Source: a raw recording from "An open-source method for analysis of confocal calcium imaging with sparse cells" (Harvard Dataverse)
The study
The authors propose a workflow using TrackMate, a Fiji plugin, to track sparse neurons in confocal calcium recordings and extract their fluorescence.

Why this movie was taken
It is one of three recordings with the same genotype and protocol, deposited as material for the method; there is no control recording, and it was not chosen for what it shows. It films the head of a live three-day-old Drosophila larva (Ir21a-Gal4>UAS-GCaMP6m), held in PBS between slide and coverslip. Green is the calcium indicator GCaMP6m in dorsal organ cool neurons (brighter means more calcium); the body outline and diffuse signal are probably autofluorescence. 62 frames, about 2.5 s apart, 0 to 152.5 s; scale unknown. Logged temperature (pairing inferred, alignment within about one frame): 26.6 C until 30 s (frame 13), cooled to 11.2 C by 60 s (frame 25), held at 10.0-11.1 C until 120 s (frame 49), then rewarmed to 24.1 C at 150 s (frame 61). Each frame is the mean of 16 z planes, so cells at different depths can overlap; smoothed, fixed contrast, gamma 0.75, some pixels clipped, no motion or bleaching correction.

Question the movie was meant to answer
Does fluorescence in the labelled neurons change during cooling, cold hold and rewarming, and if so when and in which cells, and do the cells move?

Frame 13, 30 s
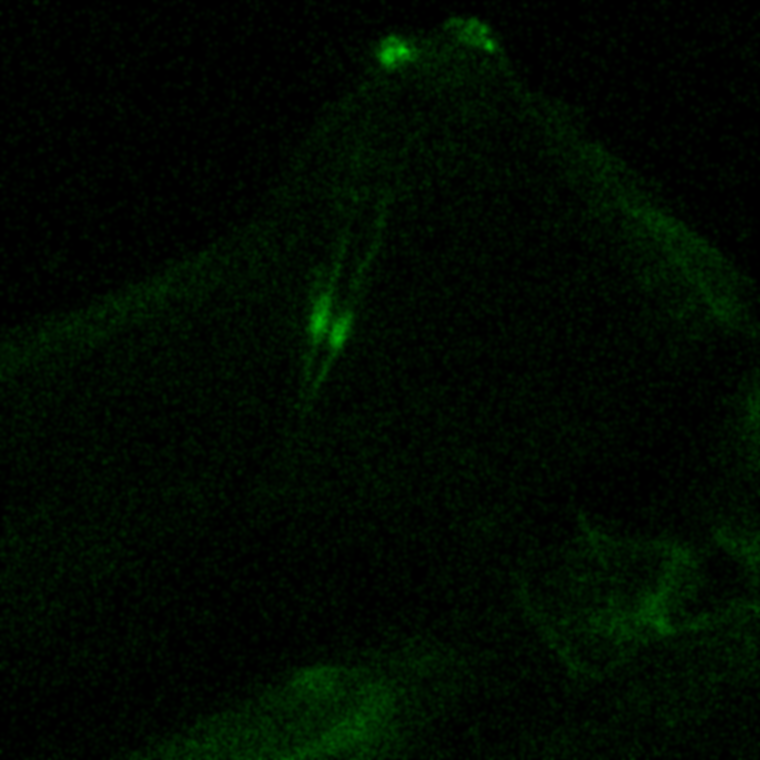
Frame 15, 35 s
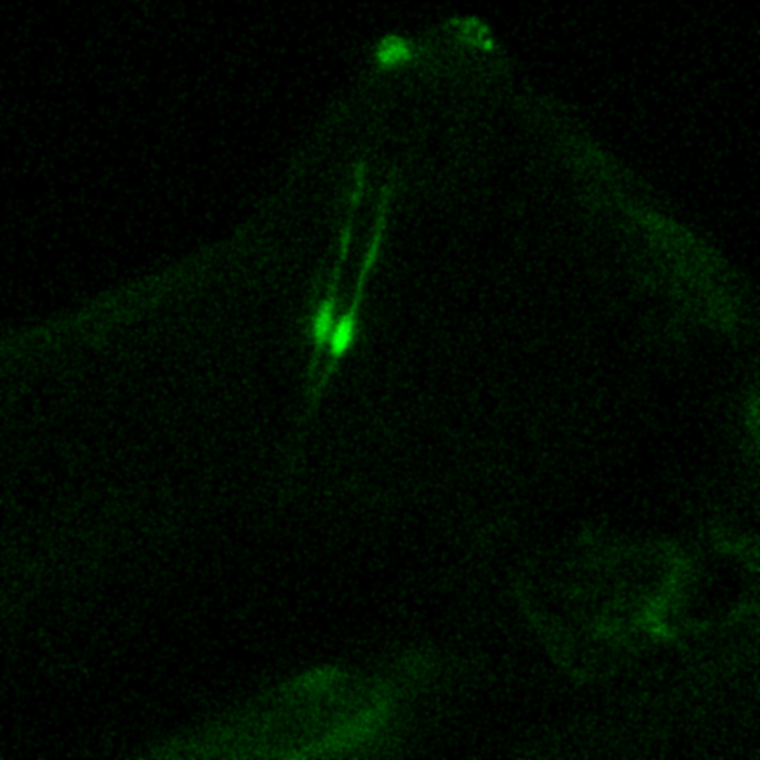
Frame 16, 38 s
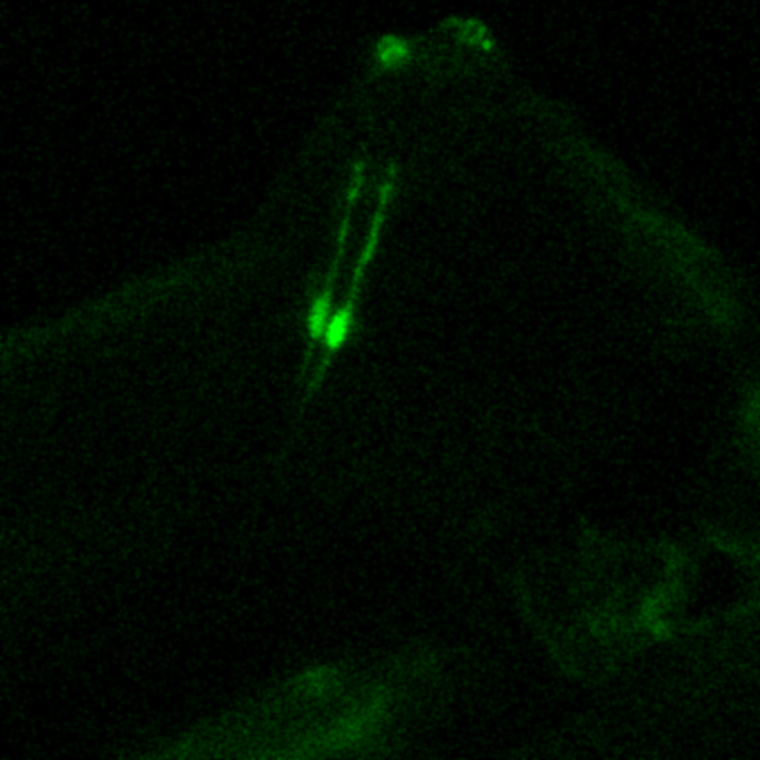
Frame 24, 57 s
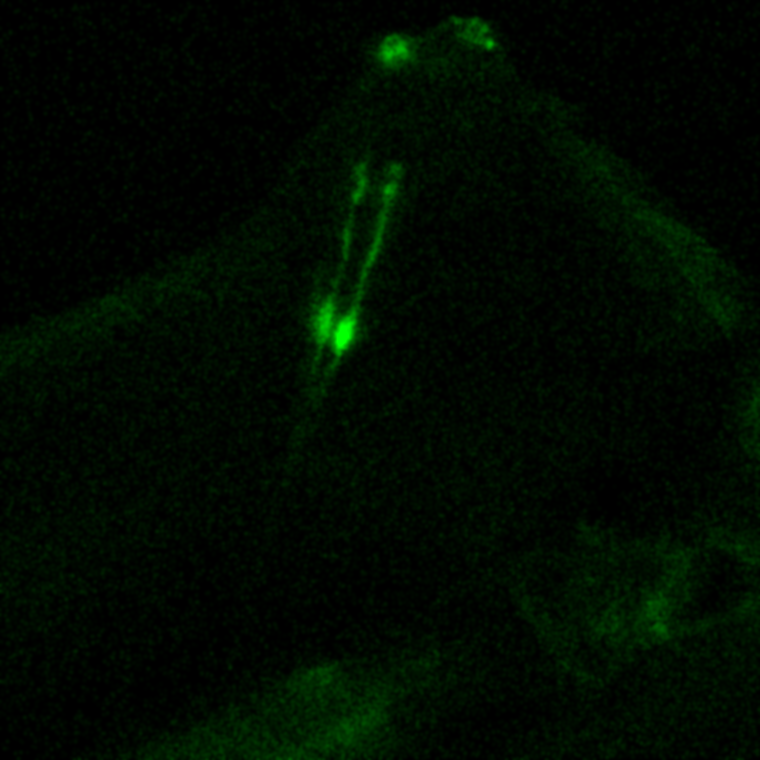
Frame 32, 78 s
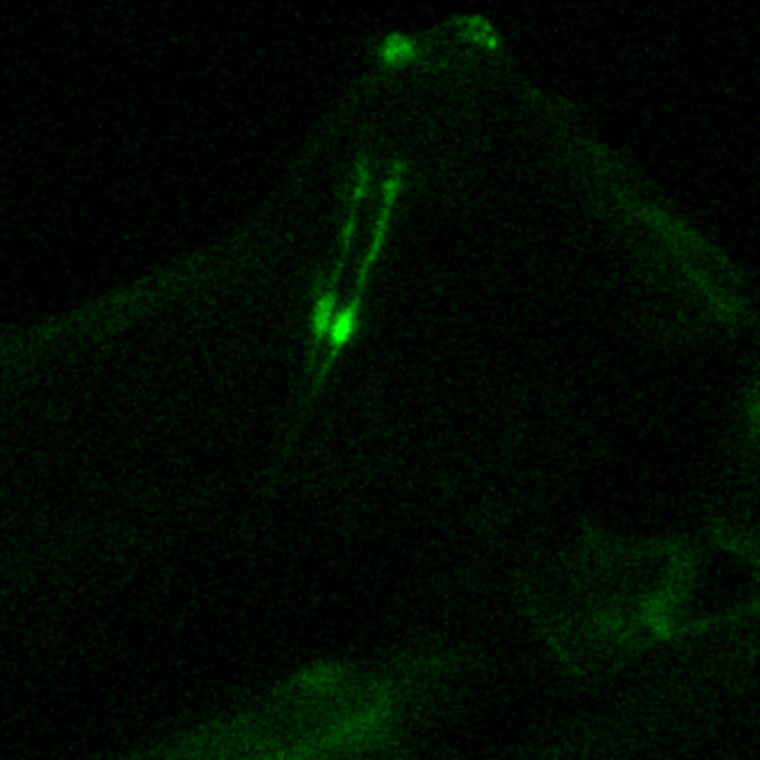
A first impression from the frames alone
The neighbour leads at both edges: first to gain on cooling, first to stop gaining, first back to baseline on rewarming. Seen in frames: at 30 s the neighbour gains most. By 35 s the first cell has overtaken it and keeps climbing. The neighbour levels off at about 38 s, then drifts down while cooling still runs to 60 s. On rewarming the neighbour is near its warm level by 125 s, while the first cell is still clearly bright and takes until about 128 s. Inference: if the two cells differed only in absolute activation temperature, the cell that turns on earlier (at warmer temperature) should turn off later on rewarming. The opposite order fits a faster, more phasic cell beside a slower, more tonic one, or a difference in calcium buffering and indicator load. A-type and B-type cool cells differ in activation temperature in other work (PMC11459462), but a difference in kinetics would be a separate property. The neighbour's smaller gain shortens its path back to baseline, so times to a fixed fraction of peak are needed.

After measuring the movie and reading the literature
One cool cell body leads, cause untested
In one of three fly larvae, one cold-sensing cell body lights up about three seconds before its neighbour on cooling and dims about two seconds earlier on rewarming, but the double lead does not repeat and the cells' axons, though dim, switch within the same frame, so a fast cell beside a slow one is not supported.

The cause of this timing difference cannot be tested here: that needs single planes and unclipped cell bodies. What can be said is narrower. In 1 of 3 larvae, one cool cell's body leads its neighbour's by more than a second at both edges.

Larval cool cells brighten on cooling and dim on rewarming. After undoing the display gamma and registering on the cells, the neighbour's body is at 0.56 of its response at frame 13, the first cell's at 0.15. Half-rise is about 29.7 s against 32.5-33.3 s; half-fall, scaled to each cell's own level before rewarming, is 123.0 s against 124.8-125.2 s. The smaller gain therefore does not explain the earlier return. "Keeps climbing" fails: the first soma is clipped from frame 15 and its unclipped rim is level by then. Decline during the hold is about equal in the somata on unclipped pixels (0.38, 0.39) and differs slightly in the dendrites (0.39, 0.46), so a phasic cell beside a tonic one is not shown.

A faster sensor should lead along the whole cell. Dendrites keep a lead of only 1.2 s and 0.3 s. The axons rise within a frame of each other and fall in the same frame, though the neighbour's axon is too weak to time its rise well. The first cell's axon precedes its own soma by over 3 s, and in temphold_4 the late cell does the same: at frame 13 its axon is at 0.73, its soma at 0.08. The neighbour's axon does not precede its soma on cooling. So 2 of 6 cells show this clearly, 2 agree but are noisy, 1 does not, 1 cannot be timed. A delay in some cell bodies is the best reading (volume, buffering or indicator load: inferred).

Merging planes could itself produce a lead at both edges, since a cell scanned later in each stack looks early. A fitted shift of 2.25 s covers much of the rim's rise and nearly all its fall; the best rise shift, 3.25 s, exceeds a frame. Smoothing fits the core's fall better, a shift fits the rim's rise better. Neither is excluded.

The double lead does not repeat. temphold_4 has a 3.9 s onset difference but both somata fall at 123.6 s; temphold_1 differs by 1.1 s and 0.2 s.

Unequal onset among cool cells is known: A-type cells are quicker than the anterior B-type (PMC11459462). A pooled trace from the same genotype shows a sustained response and rapid drop (PMC8055001). What is left is one pair's offset order and a preliminary axon-before-soma timing.

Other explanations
1. Depth-sampling phase, about 25% as main cause and likely as a contributor. Sixteen planes at 7-11 planes/s (if the rates in PMC8055001 and PMC11459462 are plane rates) take about 1.5-2.3 s. A cell scanned later in each stack would lead at BOTH edges, the reported pattern. FOR: a 2.25 s shift fits the rim's fall (6.2 against 5.9 at best) and much of its rise (33 against 135 with no shift). AGAINST: best rise shift is 3.25 s, longer than a frame; a shift fits the core's fall poorly; adjacent somata probably share planes. The per-plane files would settle it; they are not available here.

2. A faster, more phasic cell beside a slower, more tonic one, about 15%. FOR: soma order at both edges, small dendrite lead in the same direction. AGAINST: about equal hold decay, near-synchronous axons, no double lead in 2 of 2 sister movies.

3. A-type against B-type identity, about 10%. FOR: B-type is described as slower. AGAINST: it is described as the most anterior, and the late cell here is the more posterior. A dim anterior third cell does not respond measurably (44 to 47, SD 7) and may be the B-type (inferred). In temphold_1 an anterior cell brightens mainly after frame 25, so the measurement finds a B-like case.

4. Clipping or indicator saturation, about 5% alone. Saturation delays the apparent fall but would make the first onset look early; its unclipped rim is late.

5. Movement or focus, under 5%: no registered shift at frames 12-13 and no step in the third cell; depth not tested.

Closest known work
Nearest: PMC11459462 (opened). Two A-type and one B-type cool cell per ganglion; A-types respond faster, their calcium changes are 'generally' at concurrent or similar time points, B-type is the most anterior. Same: unequal onset among cool cells of one ganglion. Differs: no rewarming order and no axon-soma comparison in the passages read. It cites Klein 2015, not opened. Left as new: one pair's offset order (1 of 3 movies) and the axon-soma timing.

PMC8055001 (opened): same genotype, age and 60 s cold hold; pooled trace, no per-cell timing.

PMC4851551 (opened by keyword): three Ir21a cells respond to cooling; no timing by cell in the passages read.

PMC10641456 (opened by keyword): averages responding neurons because identity was hard to assign.

PMC4107854 (abstract only): surface-to-volume ratio shapes dendritic calcium in models; general support.

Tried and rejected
Duplicate or spliced frames: none. First registration of the sister movies hit its search limit and was redone. A first dendrite extraction with a mis-fitted ridge was replaced by straightened profiles. The valley between the axons, as a cross-talk control, was too noisy. The anterior cell in temphold_4 overlaps the left cell's dendrite and was not used. Recheck: axons split into near and far halves agree for temphold_4's right cell but not well in the main movie; temphold_4's left axon (0.92 before onset) and both temphold_1 axons (about 0.5 before onset, SD 17-22) cannot be timed. My first draft said axon-first held in both main-movie cells; that was wrong on cooling for the neighbour. Shift against smoothing fits did not separate the two causes. Searches for the preprint and for compartment kinetics in these cells found nothing direct.

